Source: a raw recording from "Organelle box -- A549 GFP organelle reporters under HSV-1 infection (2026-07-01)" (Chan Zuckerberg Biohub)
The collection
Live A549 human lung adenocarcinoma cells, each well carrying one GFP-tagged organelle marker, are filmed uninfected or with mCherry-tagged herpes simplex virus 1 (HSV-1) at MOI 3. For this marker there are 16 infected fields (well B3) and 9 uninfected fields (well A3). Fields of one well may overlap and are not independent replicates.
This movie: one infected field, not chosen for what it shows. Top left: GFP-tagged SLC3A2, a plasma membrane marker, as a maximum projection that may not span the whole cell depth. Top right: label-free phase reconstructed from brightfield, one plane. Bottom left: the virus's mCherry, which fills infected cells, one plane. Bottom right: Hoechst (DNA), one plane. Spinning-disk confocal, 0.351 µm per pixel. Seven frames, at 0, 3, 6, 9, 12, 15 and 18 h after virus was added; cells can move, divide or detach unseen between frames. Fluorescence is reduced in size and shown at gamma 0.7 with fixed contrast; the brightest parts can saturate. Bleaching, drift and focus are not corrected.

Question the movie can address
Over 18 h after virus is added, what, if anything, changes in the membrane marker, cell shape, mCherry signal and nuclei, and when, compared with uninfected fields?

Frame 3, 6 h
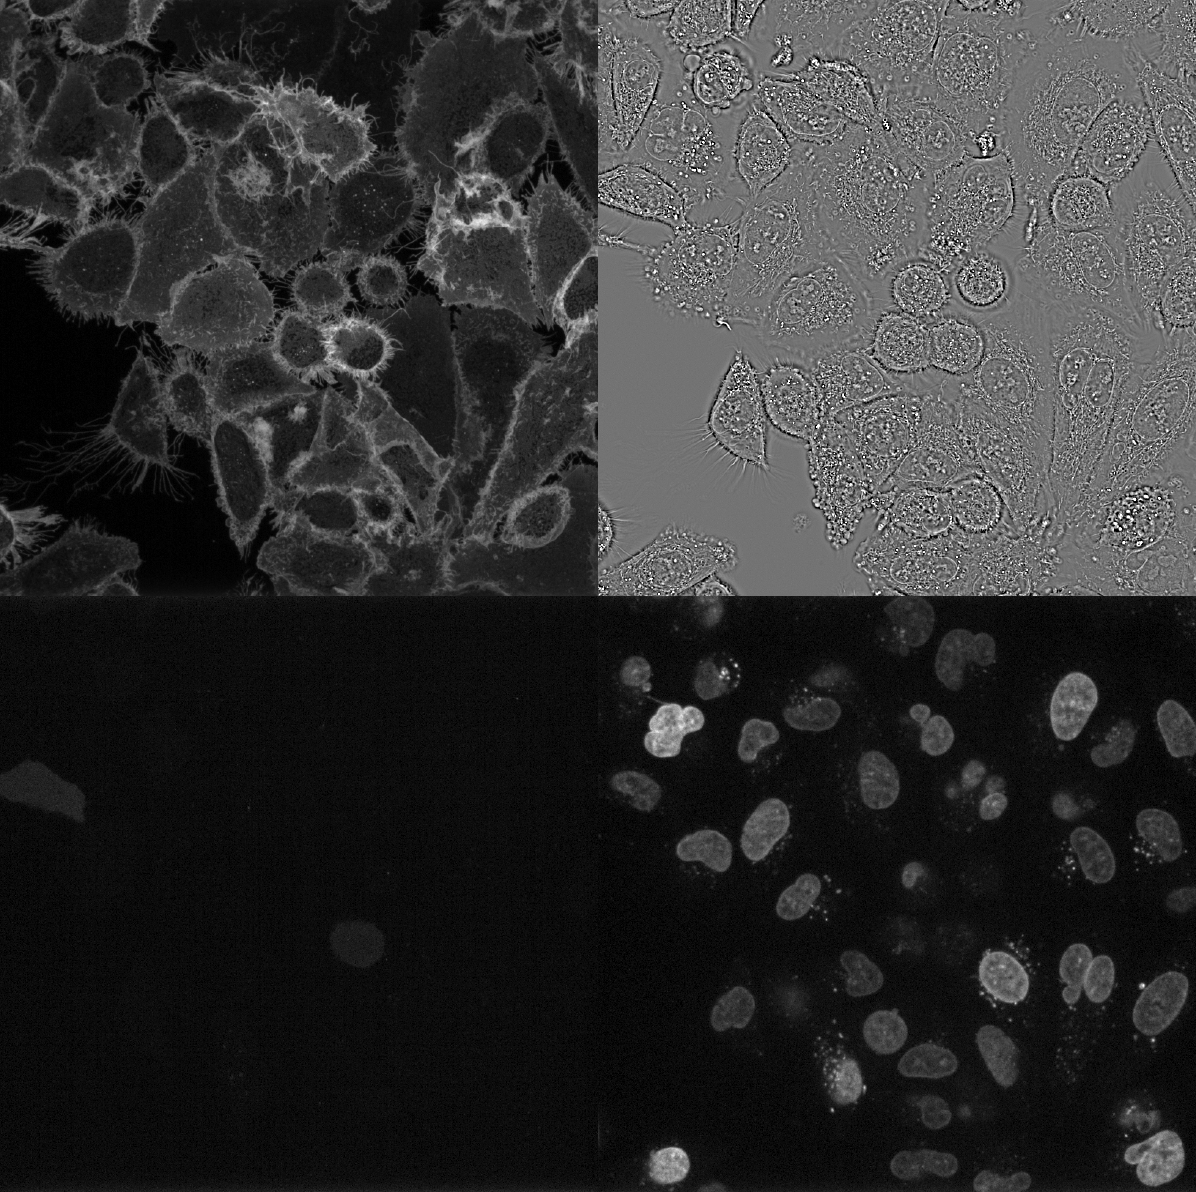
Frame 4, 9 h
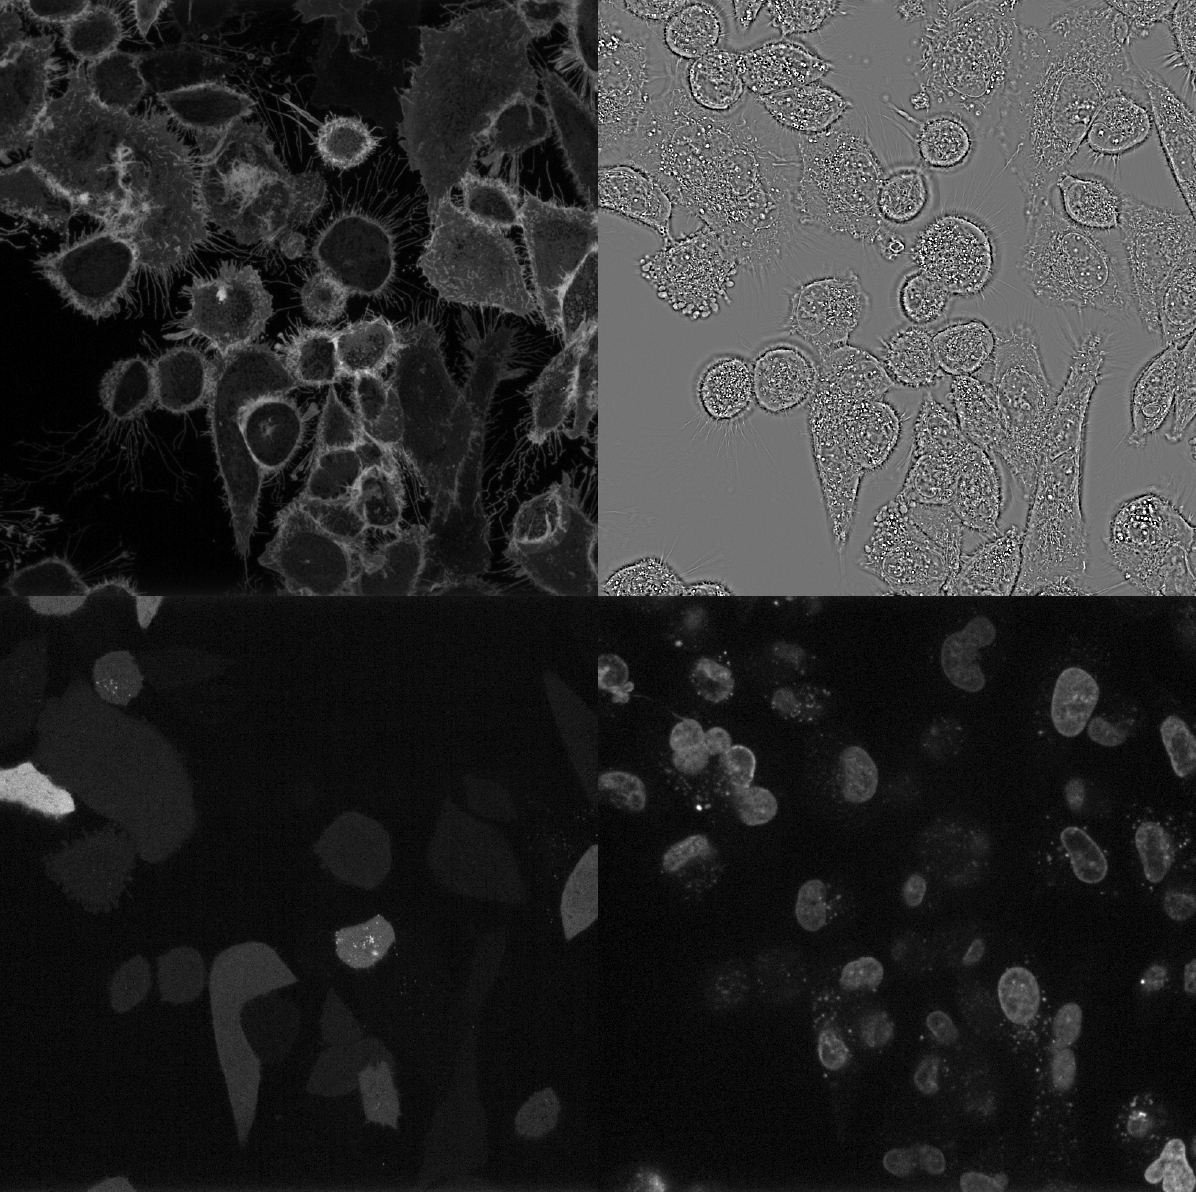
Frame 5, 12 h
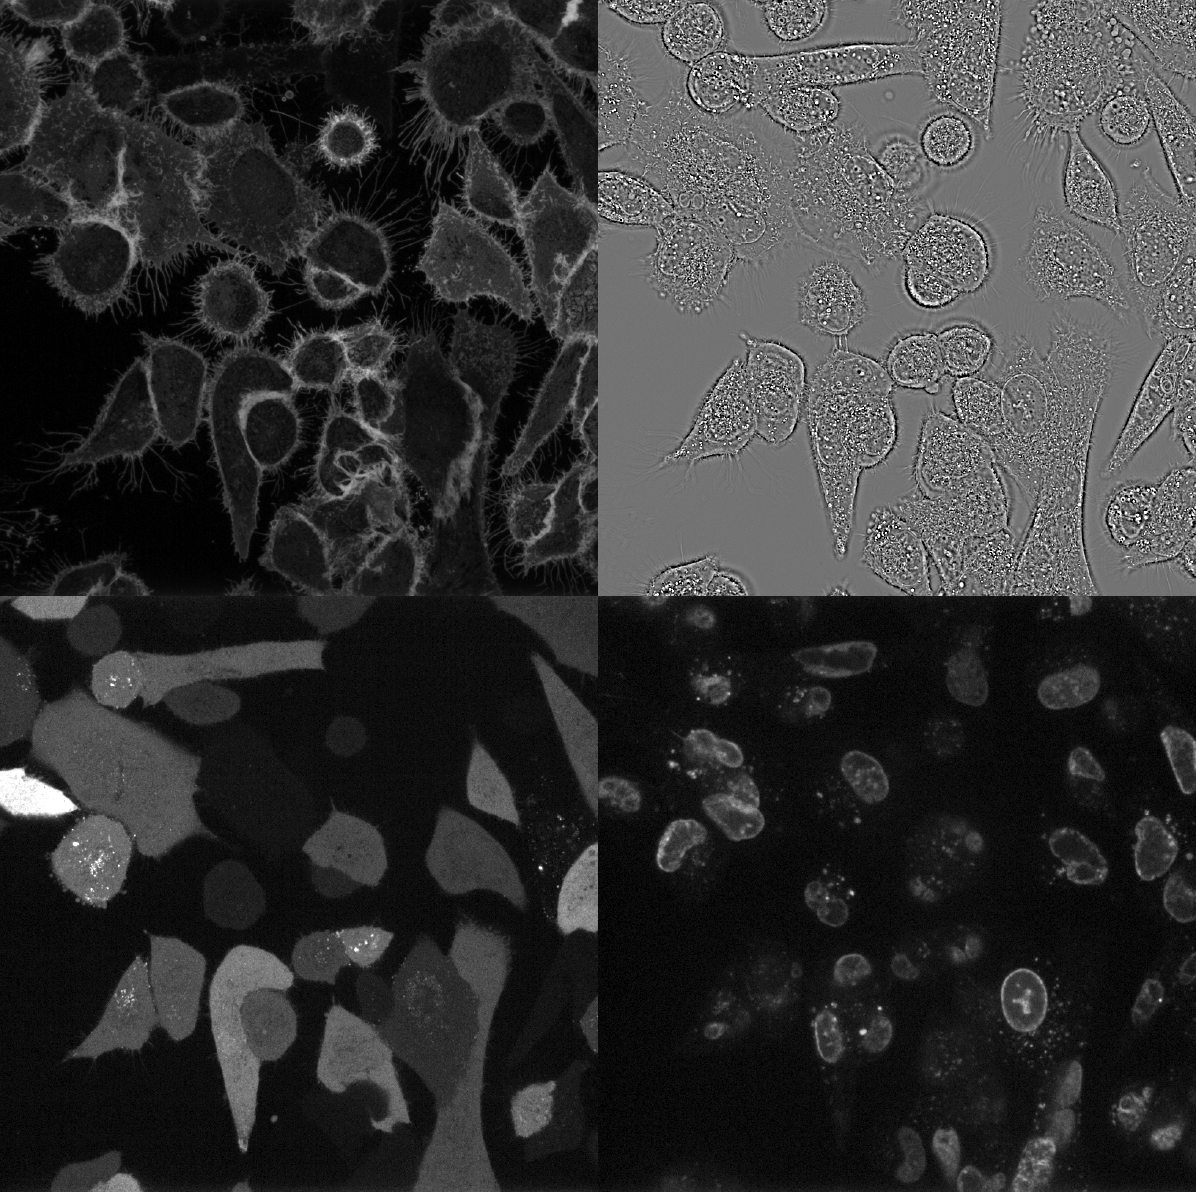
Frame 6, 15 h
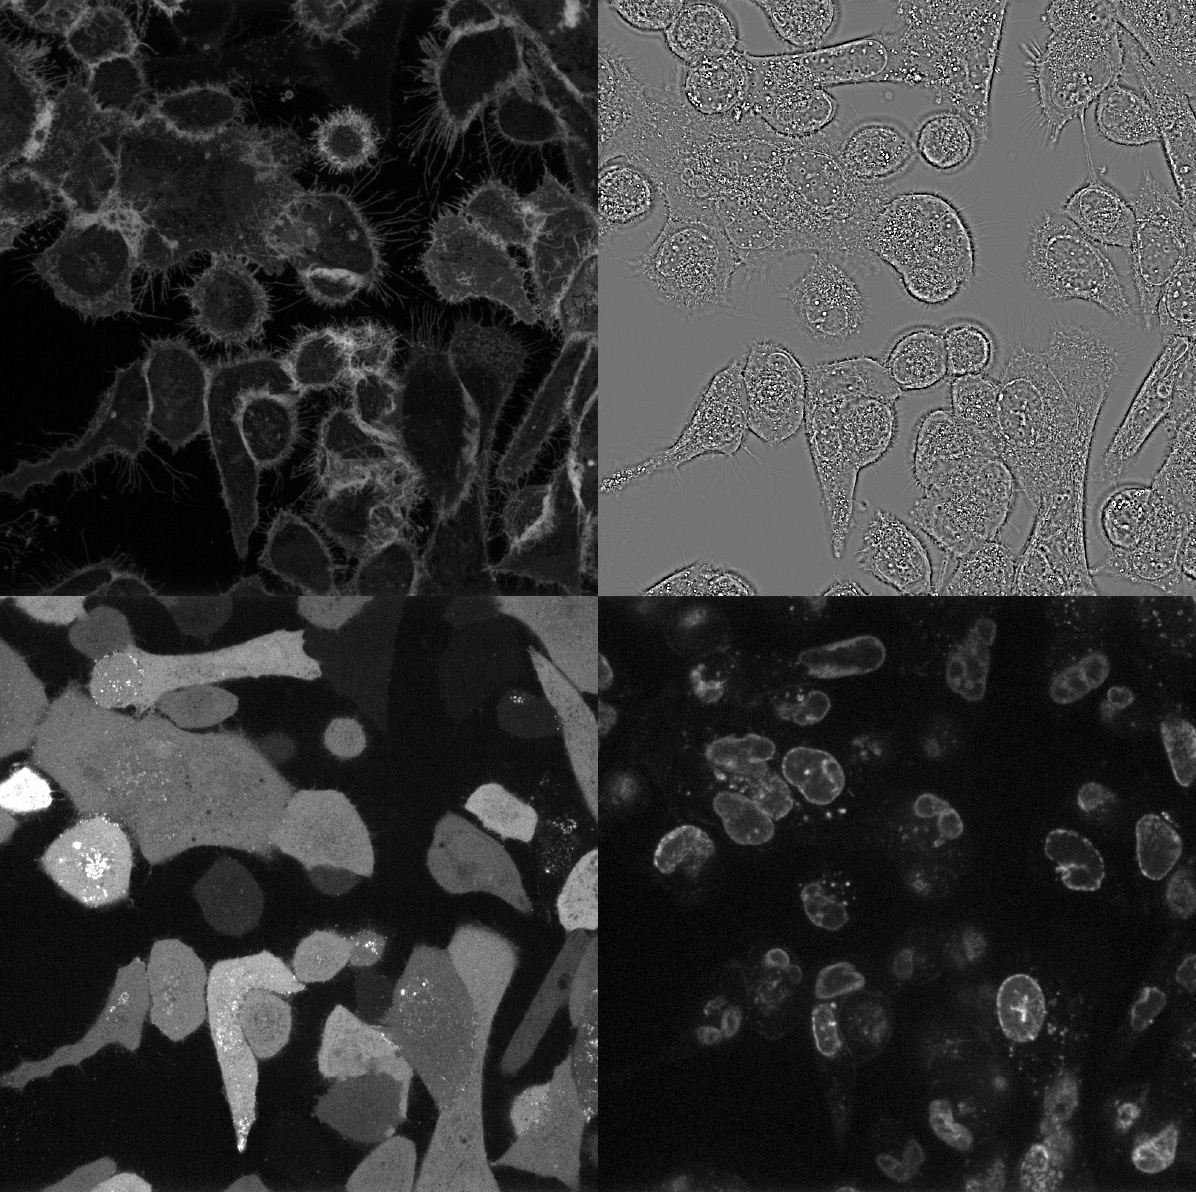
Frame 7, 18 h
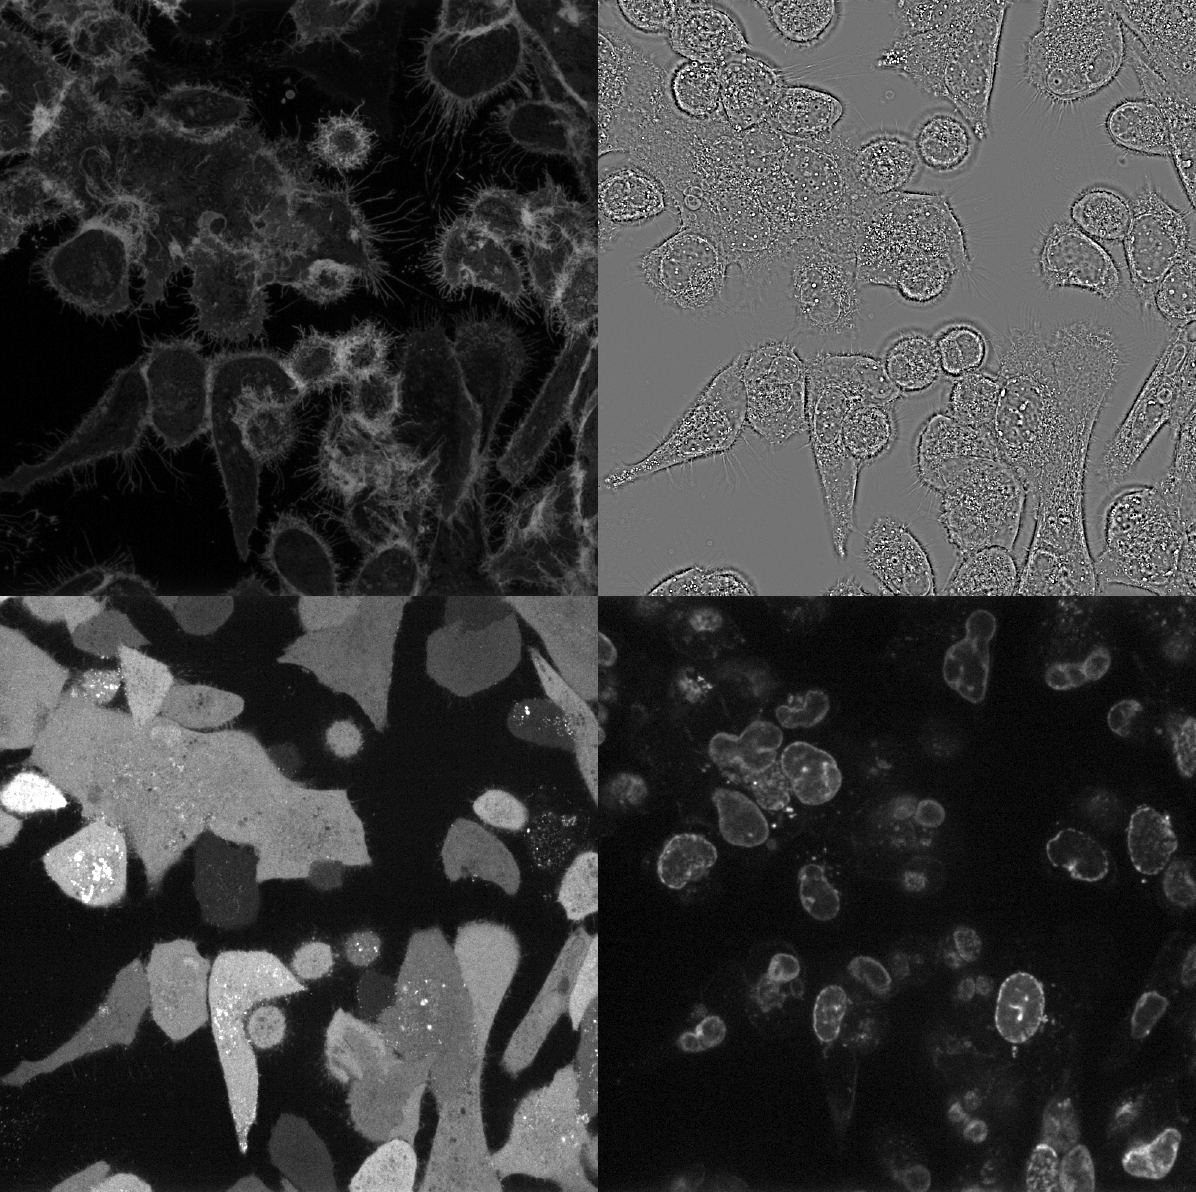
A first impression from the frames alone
Strongly expressing cells beside the syncytium do not fuse, while an almost dark one does. Frames: the earliest and brightest cell and the bright punctate cell lie next to or against the syncytium at 12-18 h and keep sharp mCherry steps, whereas a nearly dark spread neighbour merged. Inference: the neighbour's own reporter level does not predict fusion, which weakens the idea that fusion only needs enough viral glycoprotein in both partners. Possible alternatives are that the partner must be flat and adherent, that already infected cells have lost receptor from the surface (in other work, gD expression can interfere with its receptors), or that these cells never make true membrane contact.

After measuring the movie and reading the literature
No brightness rule for which infected cells fuse
Beside one giant fused cell in a herpes-infected culture, one of three faint neighbours merged and probably one of four bright ones did too, so these few cells do not show that bright infected cells resist fusion.

Three tests this claim needs could not be run: z-stacks to prove contact, receptor and gD staining, and a blind count over all 16 fields. Cause is therefore untested; only outcomes were seen.

A multinucleate, mCherry-filled cell is present from 9 h. The first reader saw two bright cells stay separate beside it while a nearly dark one merged, and those three cells are described correctly. The edge cell remains at least 2.3-fold brighter, but at 12 and 15 h only 5-7% of its border lies within 2 µm of the syncytium; at 9 and 18 h it is 26% and 21%, so contact cannot be ruled out then. The punctate cell is closely apposed and keeps its border (step 1.82-3.36). The faint cell's border falls from 9.41 at 12 h to 1.20 and 1.10, inside the range found within the syncytium, and its GFP ridge goes. A shallow dip at 15 h counts slightly against fusion. It was already expressing virus reporter at 12 h.

The generalisation is not borne out. The right-hand cell, positive since 9 h and slightly brighter than the mass at 15 h, shows border steps of 1.39 and 1.64, above the null maximum of 1.25; at 18 h they are 1.15 and 1.13, within the null. It probably fused. Around this syncytium, 1 of 3 faint neighbours merged and probably 1 of 4 bright or matched ones.

Across 18 hand-picked contacts in four fields of one well, with starting ratios of at least 3, one clear, one probable and one ambiguous merger occurred among 11; with smaller ratios, one probable among 7, two poorly scorable. Fisher's test gives p = 1.0, or 0.25 in the count most favourable to the first reader. This does not prove brightness irrelevant; it shows no rule. Two uninfected fields show no mCherry rise.

The data could mislead: mCherry is one plane, so equally bright overlapping cells can look merged; GFP is a maximum projection, so ridges can come from other depths; clipping hides late borders between bright cells; 3 h gaps hide the events.

The inference that glycoprotein requirements are weakened is not supported. mCherry is not gB, gD or gH/gL, and fusion needs fusogen on one side and receptor on the other (established knowledge). Receptor loss is possible (PMC10950026) but unmeasured. The nearest opened work, PMC5962101, already reports that partner preference varies with HSV-1 genotype, and this record gives no strain. What remains is a small, selected sample.

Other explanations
1. Late infected cells have lost receptor (gD removes nectin-1): about 0.1. FOR: shown in keratinocytes (PMC10950026); the punctate cell and the B3_5 flat pair stay separate. AGAINST: probable merger of the bright right-hand cell; the faint cell was itself expressing; faint cells also mostly stay separate (8 of 11 with ratio >=3). Untested: no stain.
2. Partner must be flat and adherent, as the sole rule: about 0.1. FOR: the merging faint cell was spread. AGAINST: the flat B3_5 pair has a step of 1.43 at 18 h, although at 15 h it was only 1.10 with a dip of 0.85.
3. No true contact: about 0.5 for the edge cell (gap at 12-15 h, little gap at 9 and 18 h), about 0.25 for the punctate cell. Untested without z-stacks; can hold together with the best explanation.
4. The faint cell did not fuse but rose by itself or overlaps: about 0.1. FOR: 10.8-fold rise elsewhere; residual dip 0.84 at 15 h. AGAINST: mCherry step and GFP ridge vanish together and stay gone.
5. Saturation or display artefact: below 0.05 for the edge cell's step, which clipping only understates.

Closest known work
PMC5962101 (opened, passages only), nearest: gBsyn mutants prefer to fuse with adjacent uninfected cells and fuse best at lower MOI, whereas gKsyn mutants and salubrinal-treated wild type appear to prefer infected partners. Same: partner infection state affects HSV-1 fusion. Differs: population measures in Vero cells with known strains. What is left as new is only a per-pair look at reporter level before fusion in live A549 cells, with too few events for a rule.
PMC10950026 (opened, passages only): new gD removes nectin-1 from infected keratinocytes, in line with superinfection exclusion. Same: proposed mechanism. Differs: tests virus entry; no cell-cell fusion test in the passages read.
PMC13556964 (review, opened, passages only): infected cells fuse with adjacent uninfected cells; clinical isolates rarely form syncytia.
PMC4810564 (not opened; abstract): gD-independent superinfection exclusion; concerns entry.

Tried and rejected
Segmentation of syncytium against edge cell gave unstable masks (22,492 to 58,460 px). The first strip across the right-hand cell missed its 15 h border (1.17); local profiles and a border search with an interior null found it at 15 h and not at 18 h. The first null in a check sampled single positions and was not matched to the search, so a check replaced it.
Equal level was rejected as proof of fusion. Weakly scored 'unfused' pairs: B3_14 bright/bright has a seam at 12 h (1.67) but clips at 15-18 h; B3_5 upper/round gives only 1.12-1.32; B3_5 flat pair is 1.10 at 15 h. B3_5 faint partner (step 42 at 12 h, 1.66 at 15 h, 1.15 at 18 h) is only probable because its GFP stays different. B3_7 faint partner (1.32, then 1.22 with dip 0.86) is ambiguous. A blind count of all contacts was not done. Three mCherry-dark-at-9-h or gapped pairs in the 11 (for example B3_7 upper faint cell, dip 0.11) may never have touched.

